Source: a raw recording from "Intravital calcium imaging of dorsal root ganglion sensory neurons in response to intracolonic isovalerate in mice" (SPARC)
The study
The authors ask whether isovalerate delivered into the colon activates sensory neurons innervating the colon in vivo, and whether serotonergic signalling is involved. Male and female NaV1.8-GCaMP6s mice aged 10-30 weeks were used. Under isoflurane, the L6 dorsal root ganglion was exposed by laminectomy, the spinal cord stabilised and a rectal catheter placed for drug delivery. Imaging covered baseline and the period after isovalerate (200 µM); a separate group received alosetron (5-HT3 receptor antagonist) 10 minutes beforehand.

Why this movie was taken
It is one of many recordings made to compare activity across animals and treatments; this mouse is in the isovalerate enema group. Grey is GCaMP6s in NaV1.8 neurons (brighter when calcium rises). Single-panel confocal movie, 371 frames from 0 to about 376 s (about 1 frame per second), 1.66 µm per pixel. Lightly smoothed, gamma 0.7, one contrast for the whole movie; movement is not corrected. Enema time and the protocol step covered are not recorded, so the file may not include the stimulus. Whether frames are single planes or projections is not stated. The recording was not selected for its content and may be uneventful.

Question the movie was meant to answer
Does GCaMP6s fluorescence in L6 ganglion neurons change during the recording, and if so in which cells, when, and for how long?

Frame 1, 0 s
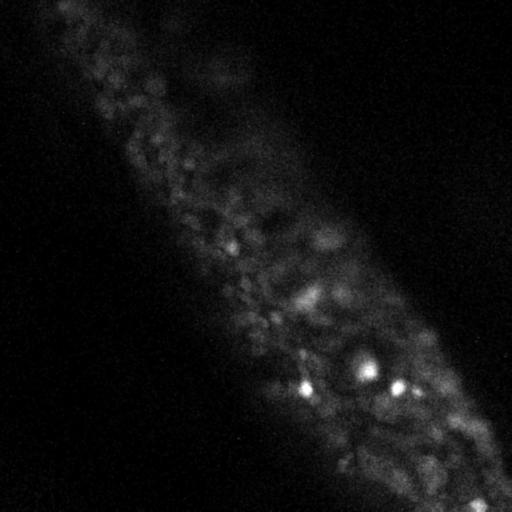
The L6 dorsal root ganglion houses the cell bodies of sensory neurons, each with one axon branch running to a peripheral target such as skin, muscle or pelvic viscera and another entering the spinal cord. GCaMP6s sits in the NaV1.8 lineage, mostly nociceptors, so colon afferents should be only a small share of the labelled cells. When such a neuron fires, spikes invading the soma open voltage-gated calcium channels, and the reporter brightens within about a second and fades over seconds. In other work, isovalerate, a microbial short-chain fatty acid, activates enterochromaffin cells, whose serotonin excites 5-HT3 receptors on nearby afferent endings. The experiment asks whether that gut signal reaches these somata.

Most of the labelled neurons now look quiet: packed somata along the ganglion glow faintly, consistent with low resting calcium. A handful stand out, including three intense cells in the more densely lit half, a weaker neighbour beside one of them, and another at the edge of the field. These neurons may be firing spontaneously, may express more reporter, or may hold calcium chronically high, perhaps after surgical injury. A single frame cannot separate these; a rise and fall would indicate activity, whereas steady brightness would leave expression or damage more likely.

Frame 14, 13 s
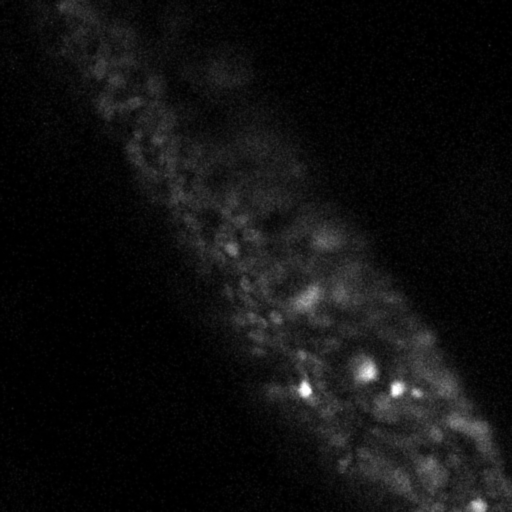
No labelled neuron shows a clear new rise in these 13 s, but a few are still clearing calcium from firing that ended about when recording began. A small soma in the fainter half fades from a weak glow to near its resting level by 8 s, another deep in the brighter half falls by about half over 6 s, and a brighter soma near the boundary between the halves dims by about a quarter in 10 s. Falls over seconds in single cells, with neighbours steady, are what calcium extrusion and GCaMP6s unbinding produce after a burst, so some ongoing discharge precedes the first frame.

The three intense cells, the weaker neighbour and the cell at the field edge all stay lit. A brief burst usually fades within seconds, so this persistence argues against a single discharge just before recording began. High reporter expression or chronically raised calcium looks more likely, though steady tonic firing could also hold a plateau. Nothing here suggests a colonic input arriving.

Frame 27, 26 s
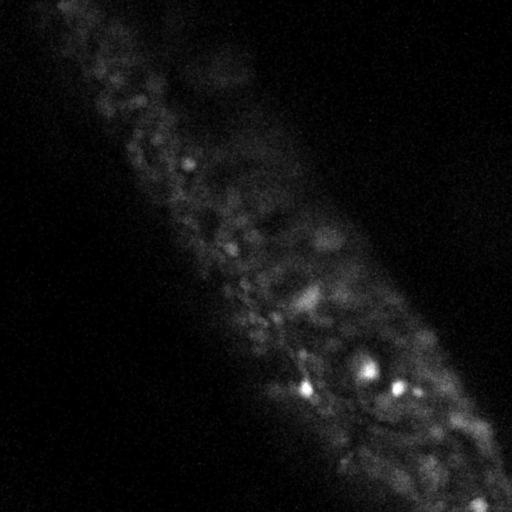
A single small neuron in the fainter half of the ganglion has raised its calcium, the first clear onset of firing in this recording. Its soma is about 14 µm across, in the range of small nociceptors. It had faded into the packed cells around it by 8 s, is still hard to tell from them at 22 s, stands out by 24 s and is still lit at 26 s. It is probably the soma that was glowing weakly at the start, so this may be renewed firing. Because the adjacent somata keep their brightness and position, a focus shift is an unlikely cause. A rise within about two seconds fits a burst of spikes opening voltage-gated calcium channels, with GCaMP6s still reporting the load. How slowly it falls should help separate a short burst from sustained firing.

One cell active alone could reflect a sparse peripheral input or spontaneous discharge. In other work about 4% of ganglion neurons fired spontaneously under anaesthesia (PMC6625980), and exposing the ganglion may promote it. Without the enema time or a tracer marking colon afferents, neither its target nor its trigger can be assigned. The three intense neurons stay bright, consistent with high expression or chronically raised calcium.

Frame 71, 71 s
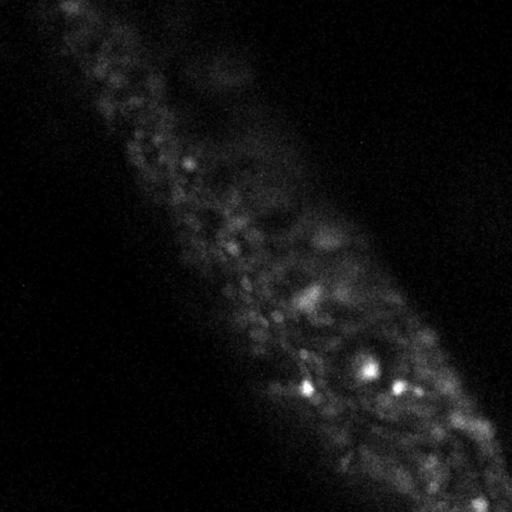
The small neuron that raised its calcium near 24 s fires in repeated bouts. Its signal peaks near 26 s, falls to about a third of that by 38 to 42 s, recovers for 47 to 60 s, sags near 64 s and is high again at 71 s, all while its neighbours hold steady. GCaMP6s should have largely cleared a single short burst within several seconds, so each recovery means new spikes reloading the soma.

It is no longer alone. A second soma, at the far tip of the fainter half, rises steeply at about 38 to 43 s, stays high to about 55 s and remains partly lit at 71 s, as expected of sustained or repeated discharge. A small cell in the same half rises briefly near 30 s, and a soma deep in the brighter half gives short transients near 63 and 71 s. These onsets are staggered by many seconds, so they fit independent spontaneous firing or separate local inputs better than the shared arrival a colonic stimulus might produce.

The three intense neurons stay bright. The middle one, between the largest and the weaker neighbour, is about a tenth dimmer than at the start, which slight bleaching could explain so far.

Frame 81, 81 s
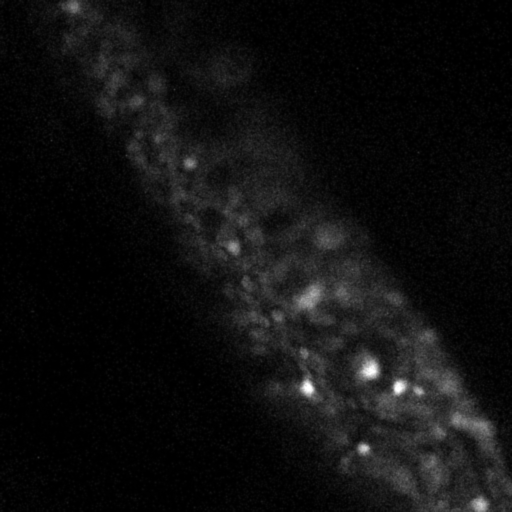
Another neuron has now raised its calcium, in the more densely lit half of the ganglion, toward the margin and well away from the first active cell. Its soma is at most a trace above the surrounding tissue at 76 s, appears clearly by 78 s and peaks near 81 s at roughly ten times its resting contrast. Calcium that builds over about three seconds suggests a train of spikes, each adding calcium before the last load is cleared, though GCaMP6s's own slow rise may account for part of the ramp. The cells around it stay in place at similar brightness, so a focus shift is unlikely.

Several cells are active at once. The first small neuron is still lit, the soma at the tip of the fainter half reloads from about 76 s, a bright soma near the boundary between the halves climbs from about 74 s, and a cell at the opposite margin of the brighter half rises modestly near 78 s. Onsets this close hint at a shared input, but each cell then follows its own course, and with so many cells firing intermittently some overlap is expected by chance. The three intense neurons show no rise that would suggest joining.

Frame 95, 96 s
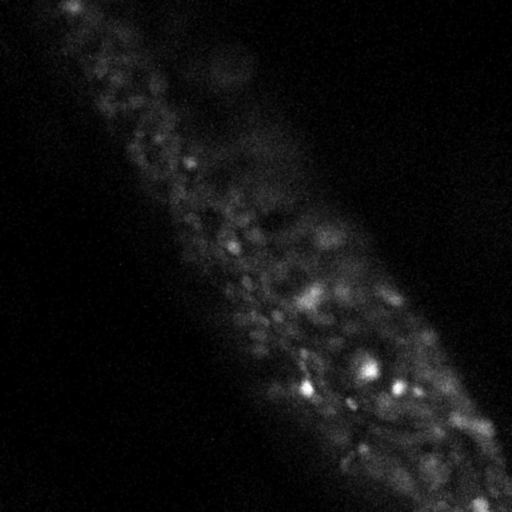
The neuron that peaked near 81 s has cleared its calcium load: its soma dims by 83 s, is almost lost in the background by 86 to 88 s, then returns at less than half its first peak at 90 to 96 s. A fall over about five seconds fits calcium extrusion and GCaMP6s unbinding after a spike train stops, and the return suggests a smaller second bout. This decay also shows that the reporter can follow recovery here, which supports repeated firing in the first small neuron, which reaches its highest signal so far near 88 s.

Two more sites now brighten in the more densely lit half. A cell at the ganglion margin, already faintly visible, strengthens from 90 s, and by 96 s an adjoining cell has risen beside it, so the pair looks like one elongated soma. A small soma near the intense neurons appears abruptly at about 95 s. The bright boundary soma and the soma at the tip of the fainter half also remain high. This is the densest run of onsets so far and hints at recruitment, but chance overlap of spontaneous firing remains plausible.

The largest intense neuron holds its plateau; the middle one is now about 15% dimmer than at the start.

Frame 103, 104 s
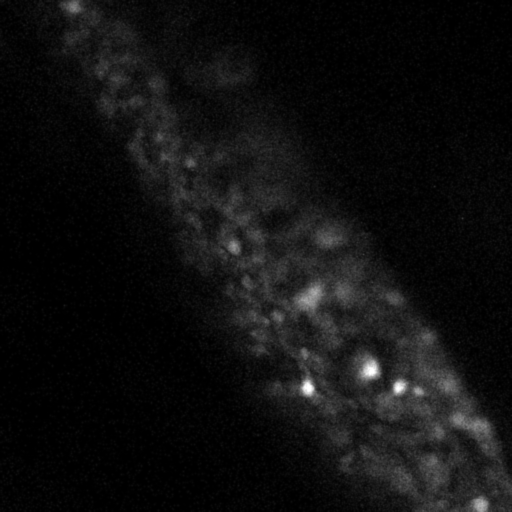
Several active neurons clear their calcium, while others stay loaded. The small soma near the intense neurons, first seen at about 95 s, is dimmer at 97 s and nearly lost by 100 s. That smooth fall in one place confirms a real transient, probably a brief burst followed by calcium extrusion. The neuron that peaked near 81 s, in its later bout, also fades by about 100 s. The elongated margin pair declines more slowly and remains faint at 104 s. The first small neuron has dropped to under half of its 88 s peak, suggesting its long discharge has slowed or paused.

The soma at the tip of the fainter half does not share this decline: it stays at full height through 104 s, and the bright boundary soma falls only slightly. A close neighbour of the first small neuron begins to rise by 104 s. Several declines overlapping in 8 s could mean a shared input has waned, but with other cells unaffected, independent bursts ending by chance are at least as likely.

The largest intense neuron is steady, while the middle one has lost about a fifth of its starting signal, more than the surrounding tissue.

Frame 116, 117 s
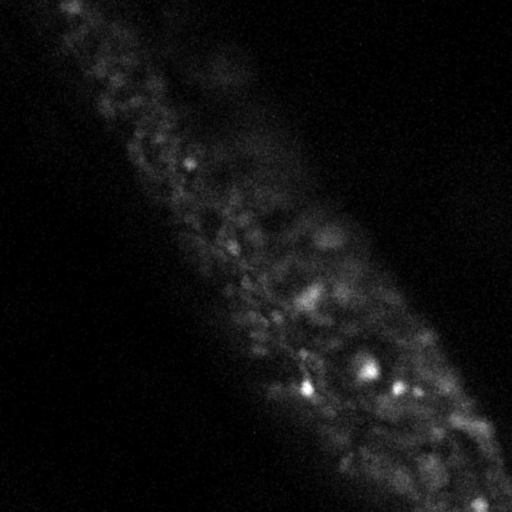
The first small neuron has resumed firing after a short pause. Its calcium fell to about a quarter of its earlier peak at 108 to 110 s, then rose from 113 s, leaving the soma more than twice as bright at 117 s as at 104 s while its neighbours held steady. This partial recovery followed by reloading is clear evidence for intermittent bouts in this cell, rather than high expression or a permanent calcium load.

Other somata fired briefly in the gap. One at the ganglion margin near the boundary of the two halves and one deep in the brighter half both jump at about 106 to 107 s and decay within several seconds, a third beside the margin of the brighter half rises with them, and a small soma between the halves peaks at 112 s and is gone by 117 s. Their near-coincident starts could reflect shared input, but most labelled cells stay silent and a few such coincidences are expected when many cells fire independently.

The elongated margin pair has returned to rest by 117 s. A broader band farther along that margin, lit since the start, is a separate structure, perhaps a fibre or adjoining cells. The middle intense neuron keeps dimming and is about a quarter below its starting level.

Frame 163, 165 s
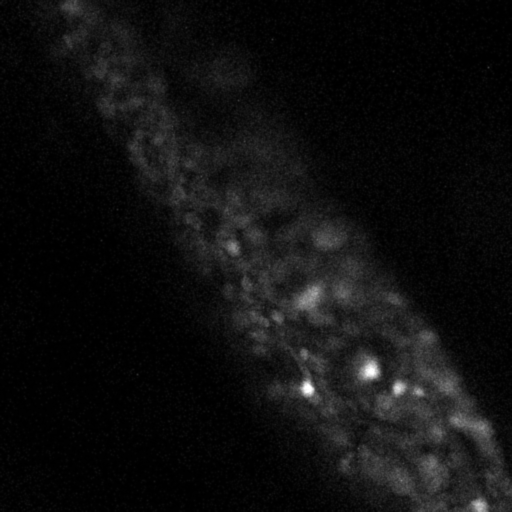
The first small neuron, the most active cell of the first two minutes, has fallen quiet. Its soma is bright at 117 s, about half as bright by 125 to 133 s, slightly recovered at 140 s, faint at 148 to 156 s and nearly indistinguishable from its neighbours at 165 s. A single GCaMP6s decay should be over sooner, so the slow, uneven decline suggests that firing became sparser before stopping, although its earlier pauses mean it may resume. The soma at the tip of the fainter half declines in parallel but is still faintly lit.

Other cells fire meanwhile. A soma beside the margin band rises at about 125 s and clears by 148 s, the close neighbour of the first neuron fires near 133 to 138 s, and a small soma deep in the brighter half is lit at 152 to 160 s. The margin cell that was part of the elongated pair at 96 s rises again at about 155 s and is fading at 165 s. The bright boundary soma switches between high and low levels in plateaus of 10 to 20 s. Staggered, cell-specific timing favours independent firing over a common colonic drive.

The middle intense neuron is now clearly dimmer, at little over half its starting level, while its close neighbour is steady. A local fall in calcium therefore fits better than bleaching or loss of focus.

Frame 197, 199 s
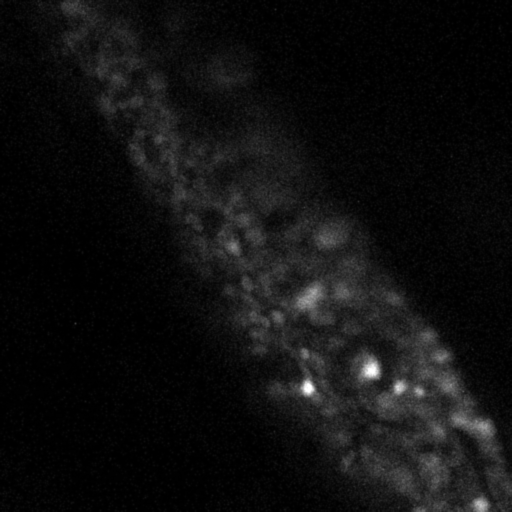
Another neuron at the margin of the more densely lit half has raised its calcium and keeps adding to it. Its soma cannot be told from surrounding tissue up to 185 s, appears at 187 s and climbs until about 199 s, roughly twice as bright as at its first appearance, while its neighbours keep their place and brightness. A signal that builds for over 11 s probably means repeated spikes are topping up the load, since GCaMP6s should have mostly cleared one short burst. The margin soma about 40 µm away is steadily lit and has been since the start, so that is probably its resting signal; the cell that fired at 156 s lies farther along the margin and has returned to rest.

Deeper in the same half, a small soma flashes at 176 s and is gone by 182 s, a brief burst like its earlier ones at 63 and 71 s. In the fainter half the first small neuron stays quiet, but its close neighbour fires modestly from about 182 to 194 s. Activity is still sparse and staggered, with no broad recruitment.

The largest intense neuron and the margin band persist; the middle intense neuron has lost nearly half its starting signal.

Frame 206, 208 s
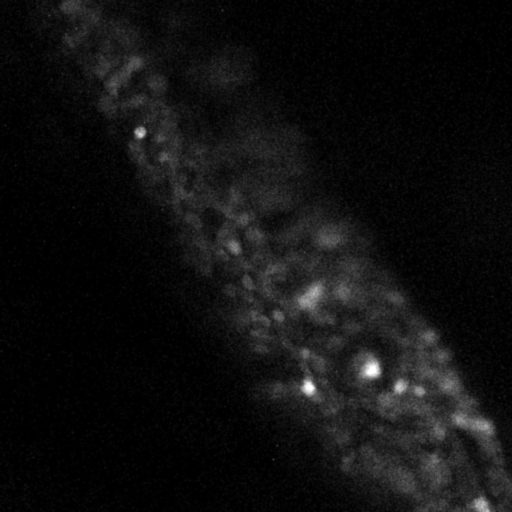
A small neuron at the edge of the fainter half has abruptly raised its calcium. Its soma is lost among its neighbours through 205 s, faint at 207 s and by 208 s the brightest cell in that half, up about tenfold above local background. So steep a rise fits a spike burst, probably at high frequency, with calcium entering faster than the cell can clear it. It lies about 100 µm from the first small neuron, which stays silent, so this is a different cell.

It does not fire alone. Farther along the same half, one end of a short band of adjoining somata rises at 206 s and the other at 208 s, each from a flat baseline while nearby outlines stay put, so these are probably calcium signals and not a focus shift. The close neighbour of the first neuron is lit again, and in the brighter half two more somata rise at about 201 and 205 s. Several onsets within 8 s could mean shared input, but only a small minority of cells take part and their starts are spread over seconds.

Meanwhile, the margin neuron that rose at 187 s fades from about 203 s to half by 208 s, as expected if its firing slowed or stopped. The middle intense neuron remains at about half its starting level.

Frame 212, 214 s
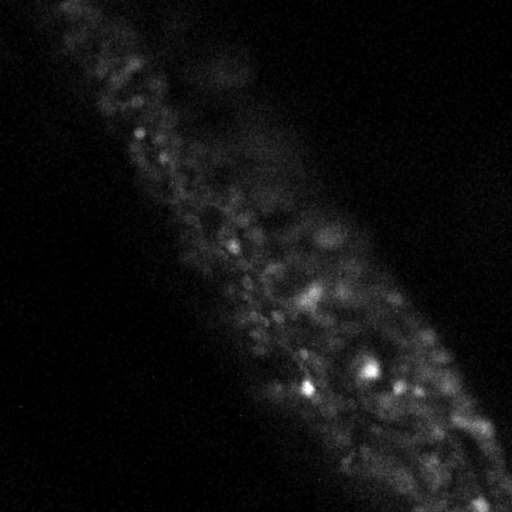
The small neuron at the edge of the fainter half is clearing its calcium load. Its soma peaks at 208 to 209 s, weakens through 210 and 211 s, and by 214 s has lost about half of its peak, still clearly above its neighbours. A steep rise followed by a fall over a few seconds is the time course expected when firing stops or slows sharply, the cell extrudes calcium and GCaMP6s unbinds it. The remaining glow may be the tail of that decay or continued spiking.

A soma about 40 µm away, active several times before, strengthens steadily from 209 to 214 s. It rises while the burst cell falls, so a focus shift affecting both is unlikely and renewed firing is the better reading. The band of somata farther along peaks at 209 s and fades more slowly, by about a third at 214 s, which makes it a real transient of its own, starting at nearly the same moment as the burst. In the brighter half a small soma deep in the tissue gives a short transient near 210 s.

These overlapping events could share an input, but they involve few cells and differ in onset and duration. The largest intense neuron holds its plateau, and the middle one continues to dim.

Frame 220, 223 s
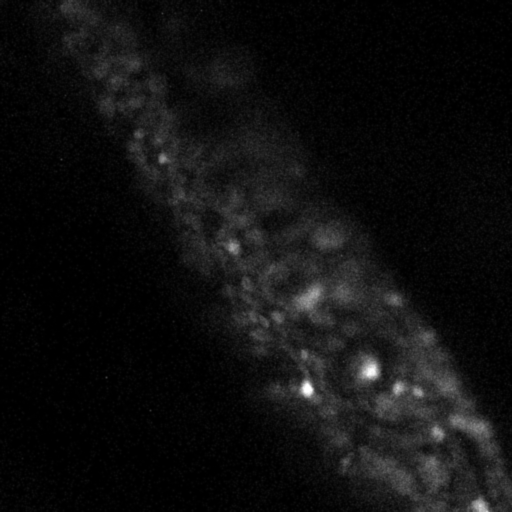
A small neuron in the more densely lit half, beside the margin band, has just raised its calcium. Its soma is only faintly visible up to 221 s and stands out clearly at 223 s, about twice its resting contrast. So abrupt and confined a change fits the start of a spike burst, though it is too early to show whether it lasts.

In the fainter half, the neuron that fired at 208 s has fired again: after falling to about half it jumps back near 216 s, then declines to about a quarter of its peak by 223 s. A second rise shows that the long tail was renewed spiking and not slow clearance alone. The soma about 40 µm away keeps gaining and is now the clearer of the two, which fits sustained firing, while the band of somata has nearly recovered.

Other cells overlap with these. The margin neuron last seen firing at 156 s is up again from about 217 s, a soma deep in the brighter half flashes at 220 to 223 s, and the boundary soma has returned to its high level. Activity thus runs in several single cells at once, each with its own timing, without group recruitment. The largest intense neuron is steady; the middle one is down to about two fifths of its starting level.

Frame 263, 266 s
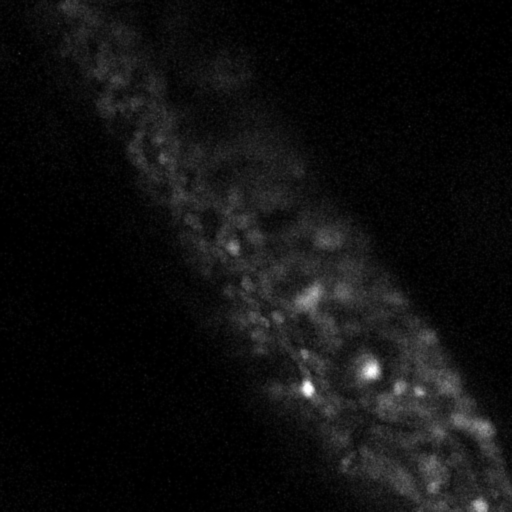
The burst that began at 223 s in the small neuron beside the margin band was brief. Its soma is already much weaker at 230 s and close to its surroundings by 237 s, while the adjoining band stays lit. That local fall confirms a real transient, with calcium cleared within about 14 s and no sign of sustained firing.

The margin neuron nearer the middle of the brighter half fires again: it fades from 223 s to 234 s, recovers to its earlier height by 246 to 254 s, then weakens to a faint signal at 266 s. Deeper in that half, one soma fires a short burst at 225 to 230 s, and another gives repeated brief transients near 226, 245, 260 and 266 s, reloading soon after each recovery.

In the fainter half, the soma still lit at 223 s declines in steps and not smoothly: it drops by about 244 s, partly recovers near 252 s and is down by half at 266 s, as expected of bouts becoming weaker. The boundary soma stays on its high plateau throughout. The ganglion is therefore not at rest, but its cells keep separate schedules, without recruitment suggestive of a shared colonic drive. The largest intense neuron is steady; the middle one has fallen to about a third of its start.

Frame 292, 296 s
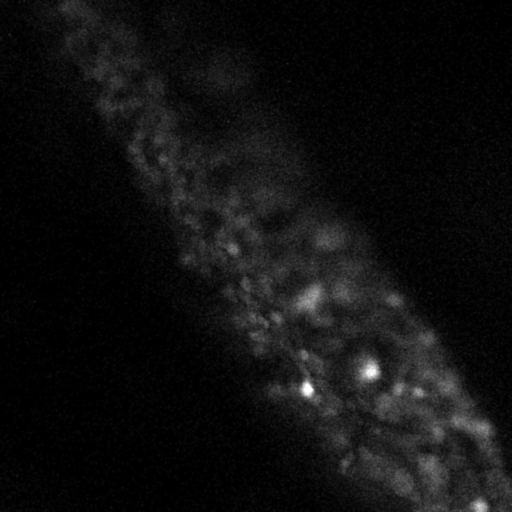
The margin neuron nearer the middle of the brighter half has resumed firing and kept it up. Its soma is faint at 266 s, stands out by 271 s and stays lit through 296 s, waxing and waning, while nearby somata hold steady, so sharper focus is an unlikely cause. Raised calcium for about 25 s outlasts one short burst and probably reflects repeated spikes reloading the cell. This is the same soma that fired near 95, 156, 220 and 250 s, so intermittent bouts are not unique to the first small neuron.

Near the boundary with the fainter half, the bright soma that has been on a plateau since about 211 s dims gradually between 271 and 291 s, as its firing ends. In the fainter half, the soma active since about 208 s falls to a low near 291 s and is recovering by 296 s.

Of the pair beside the largest intense neuron, only the middle intense cell dims, to about a quarter of its starting level; its weaker neighbour holds steady, so loss of focus does not explain it.

A small soma at the opposite margin becomes visible only at 296 s, a possible onset still unconfirmed. There is no group recruitment.

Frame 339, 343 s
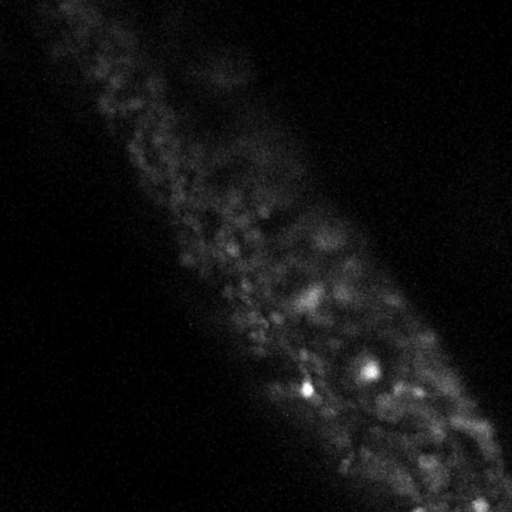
Firing picks up in several single neurons, some of them for tens of seconds. A soma only partly inside the field, at the edge of the brighter half, rises about tenfold between 312 and 316 s and is still high at 343 s, the strongest event of this interval and too long for one burst. A soma deeper in that half and a small one at its margin also gain calcium at about 305 to 312 s and stay raised for half a minute.

In the fainter half, the soma active since about 208 s brightens by 304 s, stays lit to 316 s and is lost among its neighbours by 330 s. As it fades, the first small neuron fires again after more than two minutes of quiet: it rises from 316 s, peaks near 320 s and clears by about 330 s, a real but short bout. Toward the brighter half, another small soma emerges at 322 s, peaks near 330 s, dips at 335 s and recovers by 343 s, as if reloaded. The margin soma that appeared at 296 s persists at a low level.

The margin neuron on its long plateau is dimmer by 343 s, as if its bout is ending. Onsets are spread over half a minute, which does not suggest a common colonic drive, though nearby cells could share local input. The largest intense neuron is steady; the middle one is under a quarter of its start.

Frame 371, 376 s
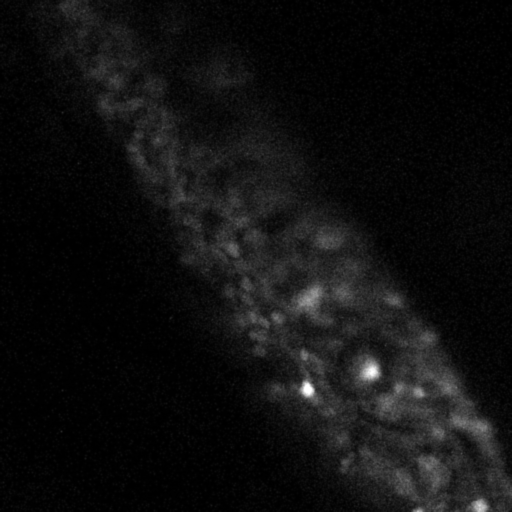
The ganglion ends the recording with a few neurons still firing. The soma at the field edge, raised since about 315 s, sags near 357 s, recovers by 363 s, sags again near 370 s and is back at full height at 376 s, so new spikes are still reloading it. The margin neuron that held a long plateau is weak from 350 to 366 s, then rises at about 370 s to nearly its plateau level, which suggests another bout. Toward the boundary with the fainter half, a small soma stays lit until about 367 s and then clears within several seconds, a fall that tissue around it does not share. The first small neuron and its close neighbour are at rest.

Over the whole movie, single neurons fired for seconds to minutes at scattered times, without broad recruitment. Spontaneous discharge or separate local inputs probably explain this best. Without the enema time, that pattern neither supports nor excludes a colonic response.

Two of the three intense neurons stayed bright throughout, favouring high expression or chronically raised calcium over bursts, though tonic firing remains possible. The middle one faded over minutes to about a fifth of its starting signal while its close neighbour stayed lit, so its calcium probably fell slowly.

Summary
The L6 ganglion houses sensory neuron somata, where spikes open calcium channels and GCaMP6s reports the load. Most labelled neurons stayed near rest, while scattered single cells fired throughout. One small neuron in the fainter half was clearing calcium at 0 s, rose at about 24 s, fired in bouts peaking near 88 s, fell to about a quarter of that peak at 108 to 110 s, was quiet by 165 s and fired once more at 316 to 330 s. A soma at the tip of that half was raised from about 38 s to beyond 150 s. Another neuron peaked at 81 s, cleared by 88 s and had a smaller bout near 95 s. One margin neuron fired near 95, 156, 220 and 250 s, then from 271 s into the 340s, and rose again at about 370 s. Others rose at 112, 187, 208 and 223 s, and a soma at the field edge was raised from about 315 s to the end.

The three intense neurons behaved differently. Two stayed bright; the middle one, between the largest cell and its weaker neighbour, faded to about a fifth of its starting signal, halving roughly every two minutes after 110 s. Its neighbour stayed lit and its own outline kept its width, so its calcium probably fell slowly.

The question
Partly answered. GCaMP6s fluorescence does change, in a minority of scattered neurons: about 40 sites made roughly 90 abrupt rises. Brief transients lasted 5 to 15 s, bouts and plateaus tens of seconds to two minutes, and the middle intense neuron declined over the whole movie. Up to six rises began within 5 s, near 92 s, and smaller clusters occurred near 107 and 207 s, but this is no more clustering than the same cells would show firing independently. Exact counts depend on the detection threshold, and the intense neurons are too bright for the display to exclude modest changes near its ceiling. An alosetron-treated ganglion from the same dataset also showed scattered rises, so such firing need not mean serotonin reached the 5-HT3 receptors. Without the enema time or a colon tracer, the movie cannot show whether isovalerate caused any of this activity.

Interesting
1. The middle intense neuron dims smoothly over minutes while adjacent cells persist. Tonic firing may have stopped, or the cell may be recovering from a calcium load caused by surgery. The dimming is clear and its cause is not. Bleaching is unlikely because the tissue as a whole lost only about 7%, and defocus is unlikely because the soma did not broaden. Electrical recording with a calcium-insensitive reference dye would test this.

2. Several neurons fired in repeated bouts with their own rhythm: the first small neuron, the margin neuron, and a bright soma near the boundary that switched between low and high plateaus before settling after 290 s. This could be intrinsic bursting or fluctuating peripheral input. I am confident of the bouts, not of their origin. Blocking the peripheral nerve would separate the two.

3. In the fainter half, the neuron that burst at 208 s and a band of somata farther along it rose within about two seconds of each other, and a soma 40 µm from the burst cell then fired for tens of seconds. They may share a target or respond to local irritation, but chance is plausible and my confidence is low. Retrograde colon tracing and repeat recordings with a known stimulus time would test it.

